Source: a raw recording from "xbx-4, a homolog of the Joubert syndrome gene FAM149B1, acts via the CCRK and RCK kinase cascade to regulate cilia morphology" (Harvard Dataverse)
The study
The authors examine XBX-4, the worm homolog of the Joubert syndrome protein FAM149B1, in sensory cilia. The collection was made to look for movement of GFP-tagged XBX-4 in AWA, amphid and phasmid cilia of wild-type and dyf-18 mutant worms, using kymographs and particle velocities. DYF-18 is the worm CCRK kinase. All recordings were deposited, including those the authors filed as not moving or discarded, so movement should not be assumed.

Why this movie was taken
It is one of the dyf-18 mutant recordings of AWA, an olfactory neuron with cilia in the head; wild-type AWA movies are the comparison. The allele is not given for this file. Grey is XBX-4::GFP from a gpa-4-derived AWA promoter (promoter and tag order inferred from the file name). Dendrites and autofluorescence may also appear. One live head, one panel, single focal plane, 488 nm; 211 frames 0.301 s apart, 0 to 63.2 s; 0.133 µm per pixel, full field about 68 µm wide. No stimulus is recorded; age, immobilisation and orientation are unknown. Frames are lightly smoothed, with fixed contrast and gamma 0.5, without bleach correction; bright spots may clip. The stack was probably motion-aligned before deposit, so shifting black edges and whole-image jumps or rotations can be artefacts.

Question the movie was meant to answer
Where is XBX-4::GFP in the AWA cilia of a dyf-18 mutant, and does any of it move along them during the recording?

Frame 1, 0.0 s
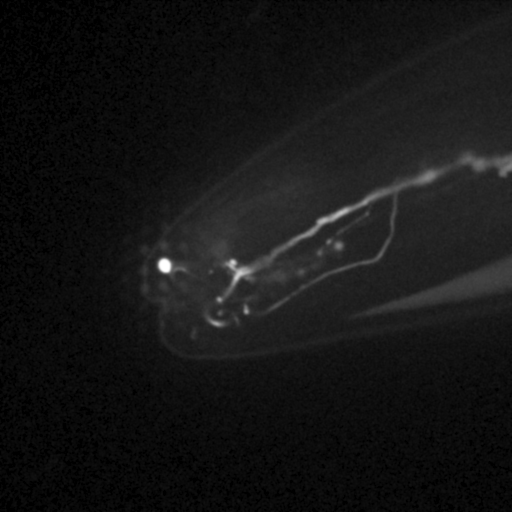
AWA is a paired olfactory neuron whose long dendrite ends near the nose in cilia, which in wild type branch into fine filaments within the amphid sheath glia and carry odorant receptors such as ODR-10. In worm cilia generally, kinesin-2 motors carry intraflagellar transport (IFT) trains outward along microtubules and dynein returns them. DYF-18, the CCRK kinase, helps regulate this traffic and cilium length. XBX-4 might travel with the trains, diffuse, or sit anchored, and the movie asks what it does when DYF-18 is lost.

At the start, XBX-4::GFP fills a thick process, probably the AWA dendrite, running tens of micrometres toward the nose. It brightens at a forked junction, likely the ciliary base, where one branch of about 5 µm leads to a spot beside a curved filament, plausibly a curled or looping ciliary branch. So the protein appears to reach at least the proximal ciliary region without DYF-18. A thin side process that meets the dendrite in projection could be an ectopic branch or another neurite. The intense spot at the nose tip could be accumulated XBX-4, a process seen end-on, or autofluorescence; it may be clipped. Because this is one focal plane, gaps need not be real breaks, and a single frame cannot show transport.

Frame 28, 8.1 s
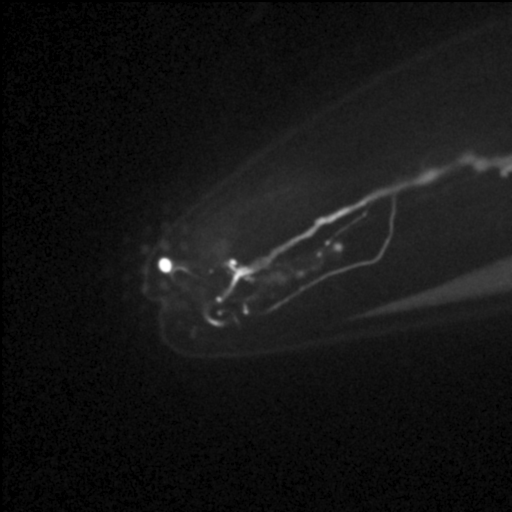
XBX-4::GFP keeps essentially the same distribution for these 8 s: the dendrite stays filled, the forked junction stays enriched, and the spot at the end of the short branch stays in place. In worm cilia generally, IFT trains move at roughly 0.5 to 1 µm/s, so one would cross this 5 µm branch in about 5 to 10 s. The persistent spots are therefore not trains in steady transit. They more likely mark anchored or stalled protein, or bends and ends of processes seen along their length. Dim trains could still pass unnoticed against the filled branch, and a steady level would also hide protein that exchanges by diffusion.

The small changes are better explained by a slight tilt or focus shift of the head than by growth or transport: the fine filament behind the nose-tip spot becomes visible a little farther back, while the curved filament loses part of its rearward end. So far, loss of DYF-18 has not visibly kept XBX-4 out of the putative proximal cilium, but its motility remains unresolved.

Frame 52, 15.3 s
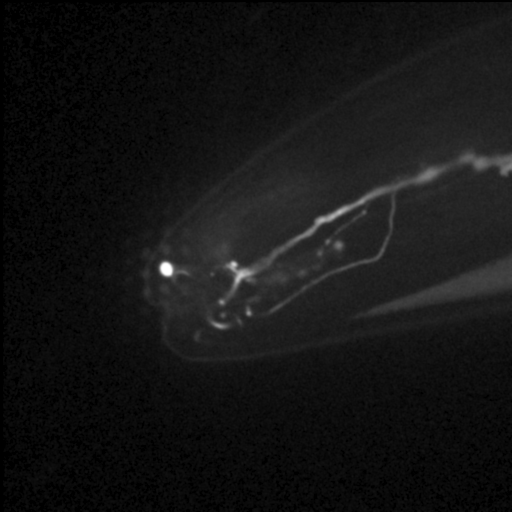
The front of the head flexes slightly late in this interval, carrying the AWA endings with it, while XBX-4::GFP shows no resolvable transport. The nose-tip spot and forked junction hold still until 14.7 s. By 15.3 s the nose-tip spot has moved about 0.4 µm and the junction about 0.2 µm, whereas the dendrite farther back stays almost fixed. A movement that grows toward the nose fits a small muscle-driven flexing, or leftover error from image alignment, rather than motors running along a cilium.

A separate change comes earlier. Between about 12.6 and 13.5 s the branch spot, the junction and the puncta beside the dendrite all dim by roughly 10 to 20% together, without moving, and the curved filament's forward limb fades in the same period. Separate structures dimming in step point to a small shift of the focal plane, not to XBX-4 leaving the cilium.

The branch spot shifts by about 0.2 µm relative to the junction, but its distance from the junction does not change, so the branch swings as one piece. That strengthens the case for anchored or stalled XBX-4, or a fixed bend or process end. Faint trains within the filled branch cannot be excluded.

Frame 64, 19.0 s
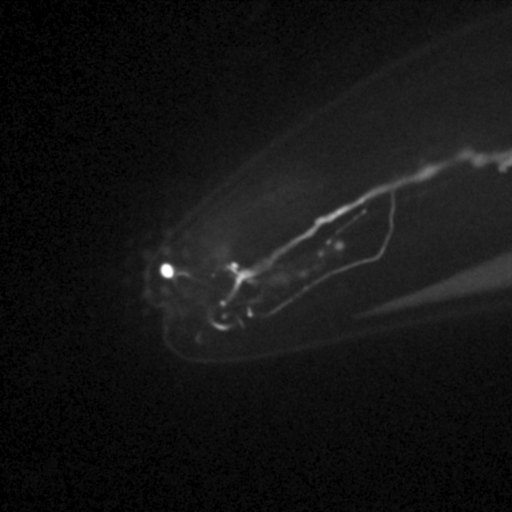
XBX-4::GFP remains essentially stationary within the AWA endings, while the visible head turns by about 1°. The nose-tip spot moves a further 0.35 µm or so by 16.0 s and then settles back a little, and over the whole interval the rear dendrite shifts 0.35 to 0.45 µm the opposite way, so a nearly rigid turn or residual alignment error explains the movement better than transport. At typical worm IFT speeds, a train would cover roughly 2 to 4 µm in this interval. The branch spot stays within about 0.1 µm of its place relative to the forked junction and the puncta beside the dendrite make no such journey, which further supports anchored or stalled protein, or fixed features of the processes.

The front part of the thin side process dims somewhat, while the short segment in the lower nose becomes clearer and the curved filament's forward limb barely changes. Opposite changes in neighbouring structures without displacement along them fit tilt through the focal plane. Whether the side process reaches the bright spot beside the curved filament is not resolved. Faint trains or diffusive exchange remain possible.

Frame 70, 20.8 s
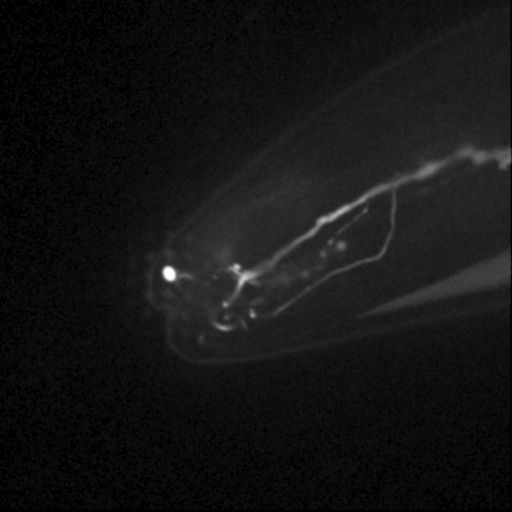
XBX-4::GFP stays locked in place within the AWA endings while the whole visible head turns slightly. Most of the turn comes after about 20.2 s: the nose-tip spot shifts by roughly half a micrometre, while the rear dendrite moves slightly the opposite way. Together these displacements fit a near-rigid rotation of about 1°, from a small body movement or the alignment step, rather than bending of the cilia or cargo running along them. The earlier nose flexing at 15.3 s may likewise have been partly such a rotation, so it is not firm evidence of muscle action.

Within that moving frame, the branch spot keeps its distance from the forked junction to within about 0.15 µm, whereas a typical worm IFT train would cover 1 to 2 µm. The puncta beside the dendrite and the curved filament also keep their arrangement. This again favours anchored or stalled XBX-4, or fixed process ends, without excluding faint trains or diffusive exchange.

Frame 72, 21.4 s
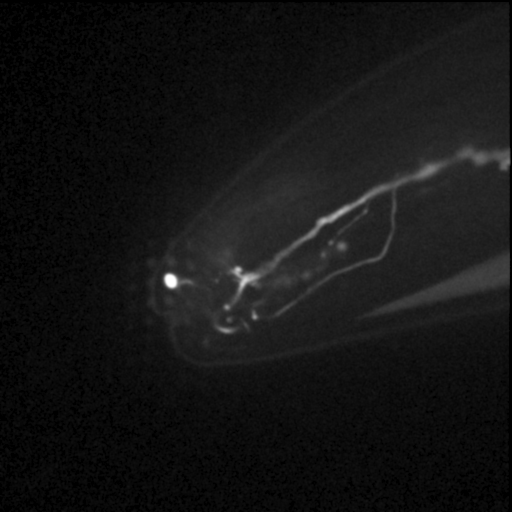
The front of the worm's head bends here, and XBX-4::GFP is carried along with the tissue. In 0.6 s the nose-tip spot travels about 0.9 µm at a fairly even pace, the forked junction and curved filament move only 0.3 to 0.4 µm in a similar direction, and the rear dendrite barely moves. One rigid rotation does not fit this uneven displacement well, so real nose flexing, probably by head muscles, now looks more likely than my 20.8 s note implied; alignment may still add a small shift.

The branch spot stays within roughly 0.1 µm of its place relative to the junction. A typical worm IFT train would cover 0.3 to 0.6 µm in this time, so this adds modest support for anchored protein or a fixed process end. The faint spot in the lower nose dims as the tissue moves, probably by leaving focus. The nose moves faster than typical IFT, so an uncorrected kymograph there could mistake bending for transport.

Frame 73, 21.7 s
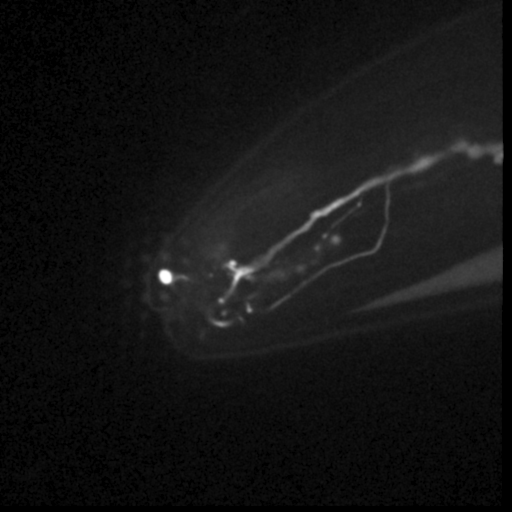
The head's apparent lurch is mostly image re-registration rather than movement by the worm, and XBX-4::GFP keeps its arrangement within the AWA endings. The dendrite, thin side process, nearby puncta and curved filament shift together by about 1.0 to 1.3 µm in 0.3 s, and the image border moves almost equally. The nose-tip spot shifts less, only about 0.8 µm, so it changes position by roughly 0.4 to 0.5 µm relative to the dendrite. That leftover difference suggests the nose is still flexing, which supports the 21.4 s reading, with head muscles as the probable cause.

The branch spot stays within about 0.1 µm of its place relative to the junction, but 0.3 s is a weak test: a typical worm IFT train would cover only 0.15 to 0.3 µm. The curved filament's forward limb becomes clearer, probably by tilting into focus rather than gaining protein. Neither the shared jump nor the nose flexing is evidence of XBX-4 transport.

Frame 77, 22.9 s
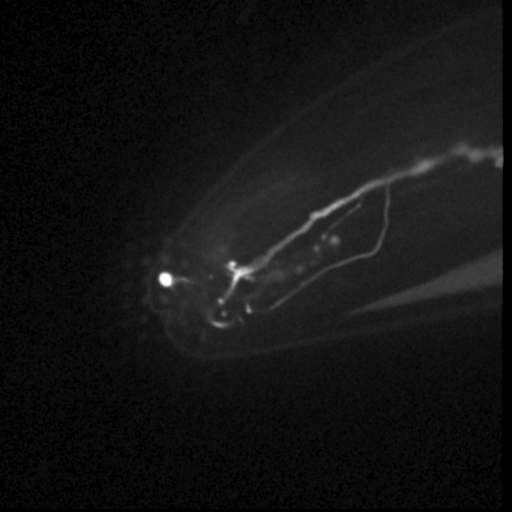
XBX-4::GFP stays in place within the AWA endings, while the head seems to bend slightly around them. Over 1.2 s a typical worm IFT train would cover about 0.6 to 1.2 µm, yet the branch spot keeps its place relative to the forked junction to within about 0.1 µm. The puncta beside the dendrite also hold their spacing. Two of them sit on a fine, straight filament about 6 µm long, so they are probably swellings or ends of a thin process rather than cargo.

The nose-tip spot and the rear dendrite both drift about 0.4 to 0.5 µm toward the same side of the head, while the junction between them barely moves. The image border drifts the same way, so realignment contributes, but rigid rotation would send the two ends opposite ways, so slight tissue bending, probably muscle-driven, is still needed.

The junction has grown roughly a third brighter since about 20 s, while the spot in the lower nose has nearly vanished and the curved filament's forward limb fades again. These opposite changes fit the bending head tilting parts of the AWA ending into and out of focus, rather than XBX-4 gathering at the ciliary base. Faint trains or diffusive exchange remain possible.

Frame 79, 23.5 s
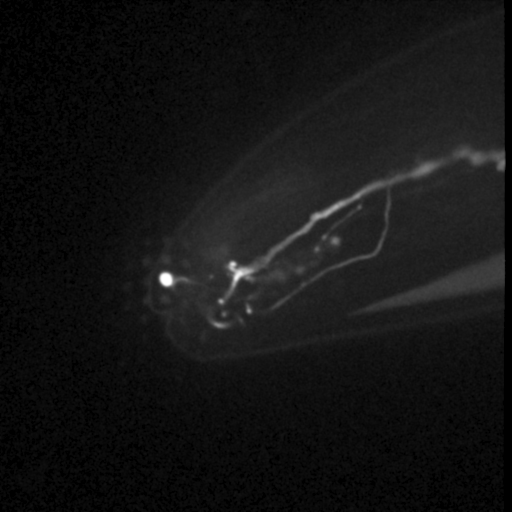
XBX-4::GFP keeps its arrangement within the AWA endings, with no resolvable transport over 0.6 s. The branch spot stays within about 0.1 µm of its place relative to the forked junction, and the puncta beside the dendrite keep their spacing. A typical worm IFT train would cover only 0.3 to 0.6 µm in this time, so this adds little beyond the longer intervals in favour of anchored or stalled protein.

The rear dendrite and body outline shift by up to about half a micrometre while the nose-tip spot and junction barely move. The image border shifts too, so this is most simply a slight rotation from realignment, perhaps with some head movement; it does not by itself support further muscle-driven bending.

The curved filament's forward limb becomes a little clearer again. Its repeated fading and return fits a process tilting through the focal plane better than repeated loss and delivery of XBX-4.

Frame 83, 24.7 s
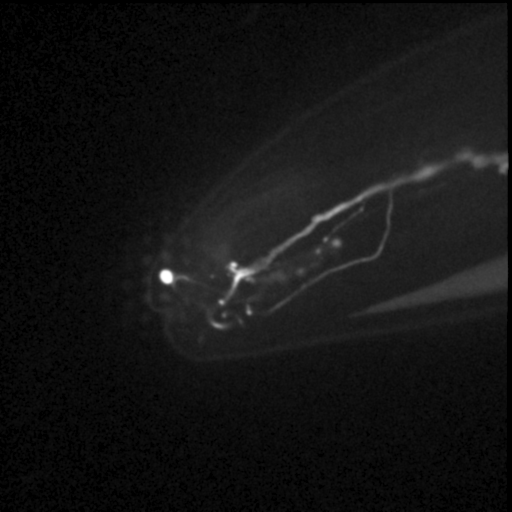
XBX-4::GFP again stays put within the AWA endings, while the tip of the nose appears to flex slightly ahead of the forked junction. The nose-tip spot moves about 0.3 µm toward the dendrite's side of the head, whereas the dendrite, side process and neighbouring puncta shift together by 0.3 to 0.4 µm roughly the opposite way. The image border shifts too, so realignment probably explains much of that common movement. The junction moves with the dendrite more than with the nose, which fits local bending better than one rigid rotation.

The branch spot stays within about 0.1 µm of its place relative to the junction, when a typical worm IFT train would cover 0.6 to 1.2 µm.

The filament behind the nose-tip spot can now be followed farther back, most simply because tilt brings more of it into focus. This makes the spot more likely to be an end or swelling of a labelled process than isolated autofluorescence, although its link to the junction remains unresolved.

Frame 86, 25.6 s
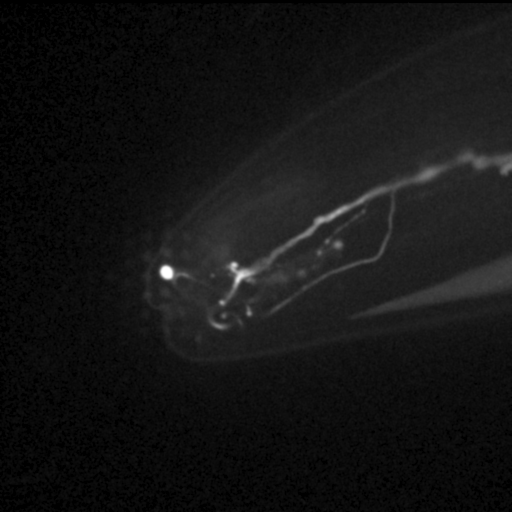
The tip of the nose keeps flexing toward the dendrite's side of the head, and XBX-4::GFP is carried with it rather than along the cilium. Measured against the forked junction, the nose-tip spot moves about 0.6 µm at a steady pace, roughly 0.2 µm in each 0.3 s; a realignment jump near 25.0 s hides part of this in the raw images. The forked junction and branch spot barely move, while the dendrite, side process and puncta share a shift of about 0.3 µm that is probably also realignment, since the image border shifts too.

The filament behind the nose-tip spot swings like a hinge, its front following the spot and its rear staying nearly fixed. This suggests that spot and filament belong to one flexible process, probably bent by head muscles. The spot's speed, about 0.7 µm/s, is within the range of typical IFT, but it moves largely across the filament, unlike cargo on microtubules.

The branch spot keeps its place relative to the junction to within about 0.1 µm, while a typical worm IFT train would cover 0.45 to 0.9 µm.

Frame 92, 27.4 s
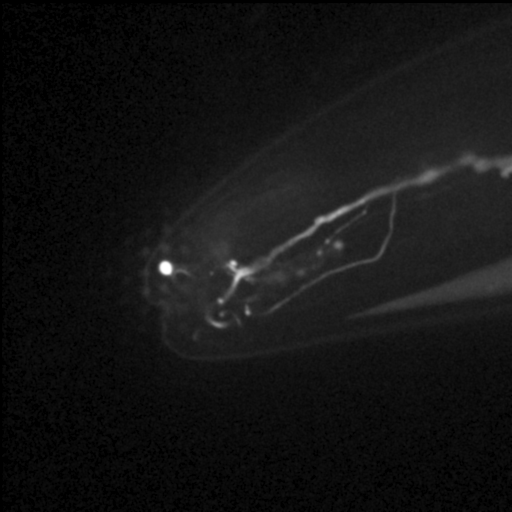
XBX-4::GFP keeps its arrangement within the AWA endings while the whole visible head turns by roughly 0.9°. The nose-tip spot shifts about 0.6 µm toward the dendrite's side, the junction and branch spot 0.2 to 0.3 µm, the puncta beside the dendrite hardly at all, and the rear dendrite about 0.3 µm the opposite way. From the branch spot backward that pattern fits one nearly rigid rotation, from realignment or a small body turn. The nose-tip spot moves about 0.25 µm more than the rotation predicts, so slight flexing of the nose probably continues, more gently than at 25.6 s.

The branch spot stays within about 0.1 µm of its place relative to the junction over 1.8 s, when a typical worm IFT train would cover 0.9 to 1.8 µm. This again favours anchored or stalled XBX-4, or a fixed process end.

In the lower nose, a faint spot resolves into a short curved segment, while the rear of the filament behind the nose-tip spot fades. Slight tilt through the focal plane explains both better than growth or cargo movement, and the segment may be another stretch of ciliary branch.

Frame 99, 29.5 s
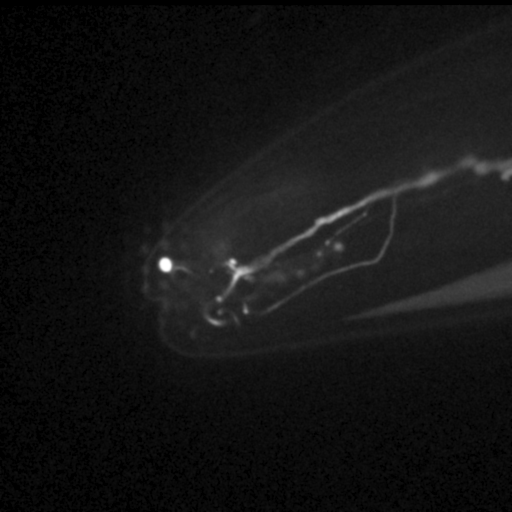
XBX-4::GFP shows no resolvable transport in the AWA endings while the visible head turns slowly by about 0.9°. The turn is spread over the interval: by 29.2 s the nose-tip spot has already moved about 0.2 µm toward the dendrite's side and the rear dendrite about 0.3 µm the opposite way, and a further 0.2 µm of nose movement comes in the last 0.3 s. The image border also shifts, so realignment probably contributes; the nose moves about 0.25 µm more than a rigid turn predicts, so some flexing may too.

Over these 2.1 s a typical worm IFT train would cover about 1 to 2 µm, yet the branch spot stays within about 0.1 µm of its place relative to the forked junction, and the curved filament and the puncta beside the dendrite keep their arrangement. That adds to the case for anchored or stalled protein, or fixed process ends, though faint trains or diffusive exchange could still be missed.

The short curved segment in the lower nose shrinks back toward a spot, while the side process can be followed slightly closer to the bright spot beside the curved filament. Both changes fit tilt through focus, and a link there remains a possibility.

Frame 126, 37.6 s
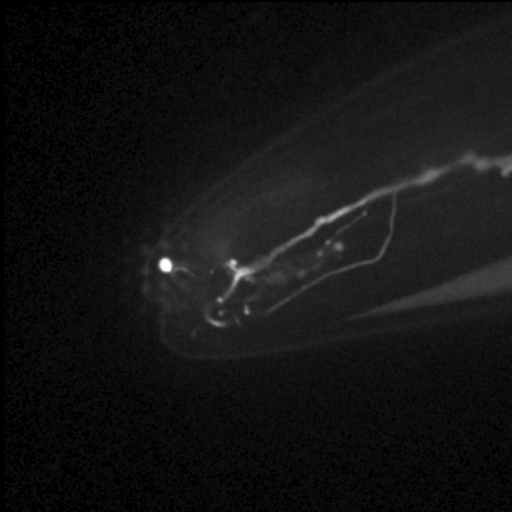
XBX-4::GFP stays put in the AWA endings over the longest interval since the start, which makes this one of the stronger tests so far. A typical worm IFT train would cover about 4 to 8 µm in 8.1 s, roughly the whole forked branch or more. Yet the branch spot remains within about 0.1 µm of its place relative to the junction, and the curved filament and the puncta beside the dendrite also hold their positions. This favours anchored or stalled protein, or fixed process ends, over cargo in steady transit; faint trains within the filled branch and balanced diffusive exchange remain possible.

The head is not motionless throughout. Until about 34 s the nose wavers by 0.2 to 0.3 µm and the rear dendrite drifts back by 0.4 to 0.5 µm, a slow turn of about 0.9° that reverses the previous one and may be partly realignment; after that everything is still.

The front stretch of the side process, near the spot beside the curved filament, dims by around 15%. As its course is unchanged, a slight loss of focus is likelier than retraction, so the possible link to that spot remains unresolved.

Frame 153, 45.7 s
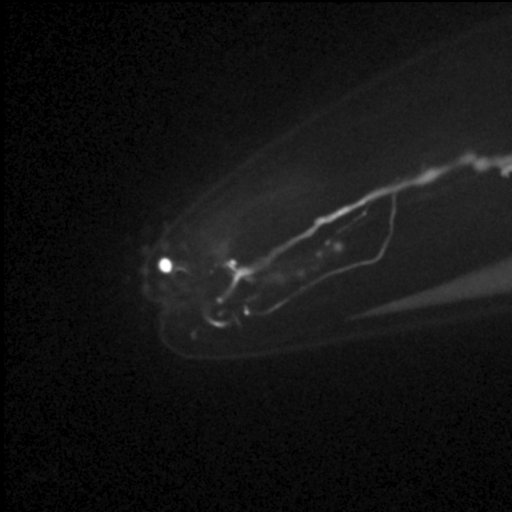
XBX-4::GFP stays in place for another 8 s, but the plane of view through the AWA ending changes abruptly near 40 s. Between 39.7 and 40.3 s the branch spot, the forked junction and the puncta beside the dendrite all dim by about 30% together, while the spot beside the curved filament brightens slightly, and none of them moves by more than about 0.1 µm. The new levels then hold to 45.7 s. Separate structures changing in step within 0.6 s fit a small step of the focal plane, from the microscope or the worm shifting in depth; bleaching would be gradual, and XBX-4 could hardly leave the junction and unconnected puncta at once.

The same step makes the front stretch of the side process, about 2 µm long, easier to follow, curving up to the bright spot beside the curved filament. It retraces a course seen faintly before, so this is not growth or protein arriving. The spot is now more likely to be this process's end, a swelling or a bend into another plane. Whether the process is an ectopic branch of the AWA neuron or a separate neurite remains open.

The branch spot stays within 0.05 µm of its place relative to the junction, although a typical worm IFT train would cover about 4 to 8 µm. With almost no head movement, this is the cleanest test so far and again favours anchored or stalled XBX-4, or fixed process ends.

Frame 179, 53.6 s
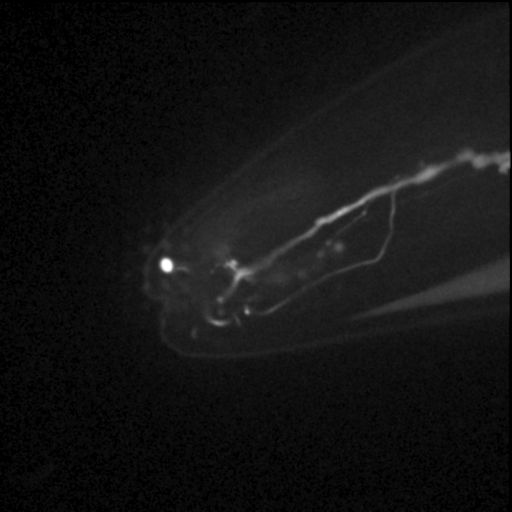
XBX-4::GFP keeps its arrangement in the AWA endings while the focal plane steps once more. At 51.2 s the branch spot, the forked junction and the puncta beside the dendrite dim together by about a quarter within a single 0.3 s frame, without moving along any process, and stay dim. As at 40 s, an abrupt shared change fits a small focus step, not protein leaving the cilium.

The branch spot stays within about 0.1 µm of its place relative to the junction over 7.9 s, when a typical worm IFT train would cover about 4 to 8 µm, and the head is nearly motionless until the step. Anchored or stalled XBX-4, or fixed process ends, remain the best reading; faint trains or balanced exchange could still be hidden. The swellings along the rear dendrite keep their spacing too, so they are probably fixed varicosities or bends rather than travelling cargo.

After the step the side process is clearest right up to the spot beside the curved filament, which supports a link there, and small projections on the dendrite and a fine line beside its rear stretch become clearer. These are most simply existing processes entering focus. In the last 0.6 s the rear dendrite shifts by about 0.4 µm, probably realignment, since the image border moves as well.

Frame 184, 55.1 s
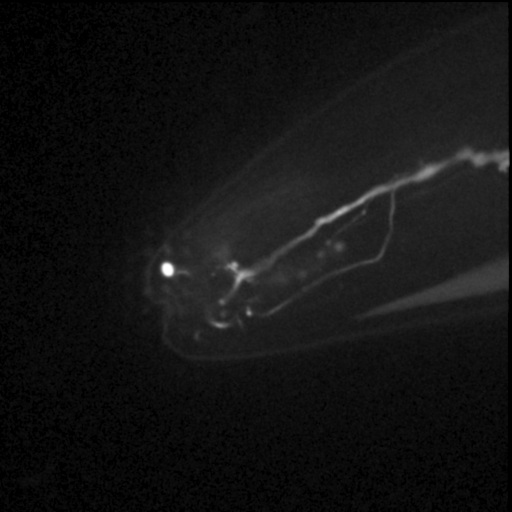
The front of the head swings slightly toward the side where the side process runs, and XBX-4::GFP is carried with it without moving along the AWA endings. The movement builds gradually over 1.5 s: the nose-tip spot shifts by roughly 0.5 to 0.6 µm, the junction, branch spot and curved filament by about 0.4 µm, and the puncta beside the dendrite barely move. The rear dendrite shifts only about 0.2 µm, roughly the opposite way. That pattern fits a turn of about 1°, perhaps with slight bending of the front of the head, and cannot separate muscle action from realignment.

The branch spot stays within about 0.1 µm of its place relative to the junction, when a typical worm IFT train would cover about 0.75 to 1.5 µm. This modestly supports anchored or stalled XBX-4, or a fixed process end. The curved filament's forward limb fades as the head turns, again most simply by tilting out of focus.

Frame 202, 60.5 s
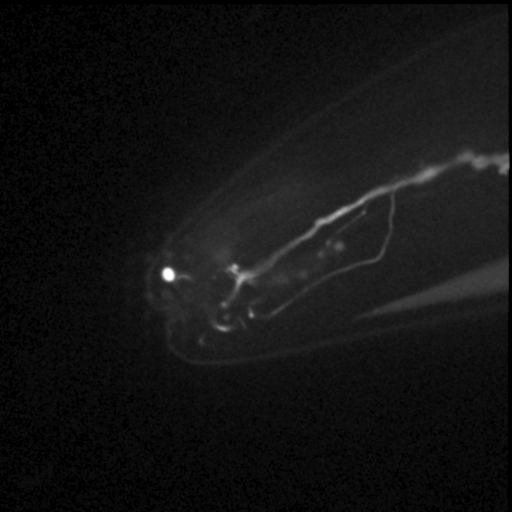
XBX-4::GFP stays in place within the AWA endings, while the front of the head swings further toward the side where the side process runs. The nose-tip spot wavers by about 0.2 to 0.3 µm until 58.7 s, during which the rear dendrite drifts slowly by a similar amount. Then, from 58.7 to 60.5 s, the nose-tip spot moves roughly 0.6 to 0.7 µm, the junction and the branch spot 0.3 to 0.5 µm, and the puncta and rear dendrite hardly at all apart from a realignment jump of about 0.1 µm in the last frame. A front that moves while the rear stays put fits real bending of the nose, probably muscle-driven, better than one rigid turn.

The branch spot shifts by about 0.2 µm relative to the junction in the direction the nose is moving, as the bending swings the branch. A typical worm IFT train would cover about 2.7 to 5.4 µm in this interval. This again favours anchored or stalled XBX-4, or a fixed process end; faint trains or balanced diffusive exchange could still be hidden.

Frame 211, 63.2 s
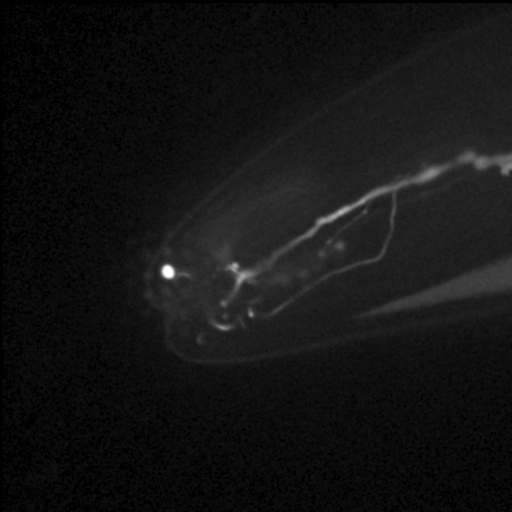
XBX-4::GFP ends the recording in the arrangement it began with, while the nose swings partly back toward the dendrite's side. The nose-tip spot shifts about 0.4 µm and the junction and branch spot about 0.2 µm or less, so slight flexing or residual realignment explains this better than transport. The curved filament's forward limb and the short curved segment in the lower nose become clearer, as does the faint line beside the rear dendrite; all have appeared before, which fits tilt through focus.

The branch spot stays within about 0.1 µm of its place relative to the junction, when a typical worm IFT train would cover 1.4 to 2.7 µm. It is now only about half as bright as at the start, but most of that loss came in abrupt steps shared with unconnected structures, so it reflects focus, with some bleaching, rather than XBX-4 leaving.

Across the 63 s the branch keeps its length, about 4.6 µm, to within about 0.1 µm. XBX-4 appears to reach the putative proximal cilium without DYF-18 but shows no resolvable movement there, so much of it is probably anchored, stalled or slowly exchanging. Faint or rare trains remain possible, and this one worm cannot show that the stillness is due to loss of DYF-18.

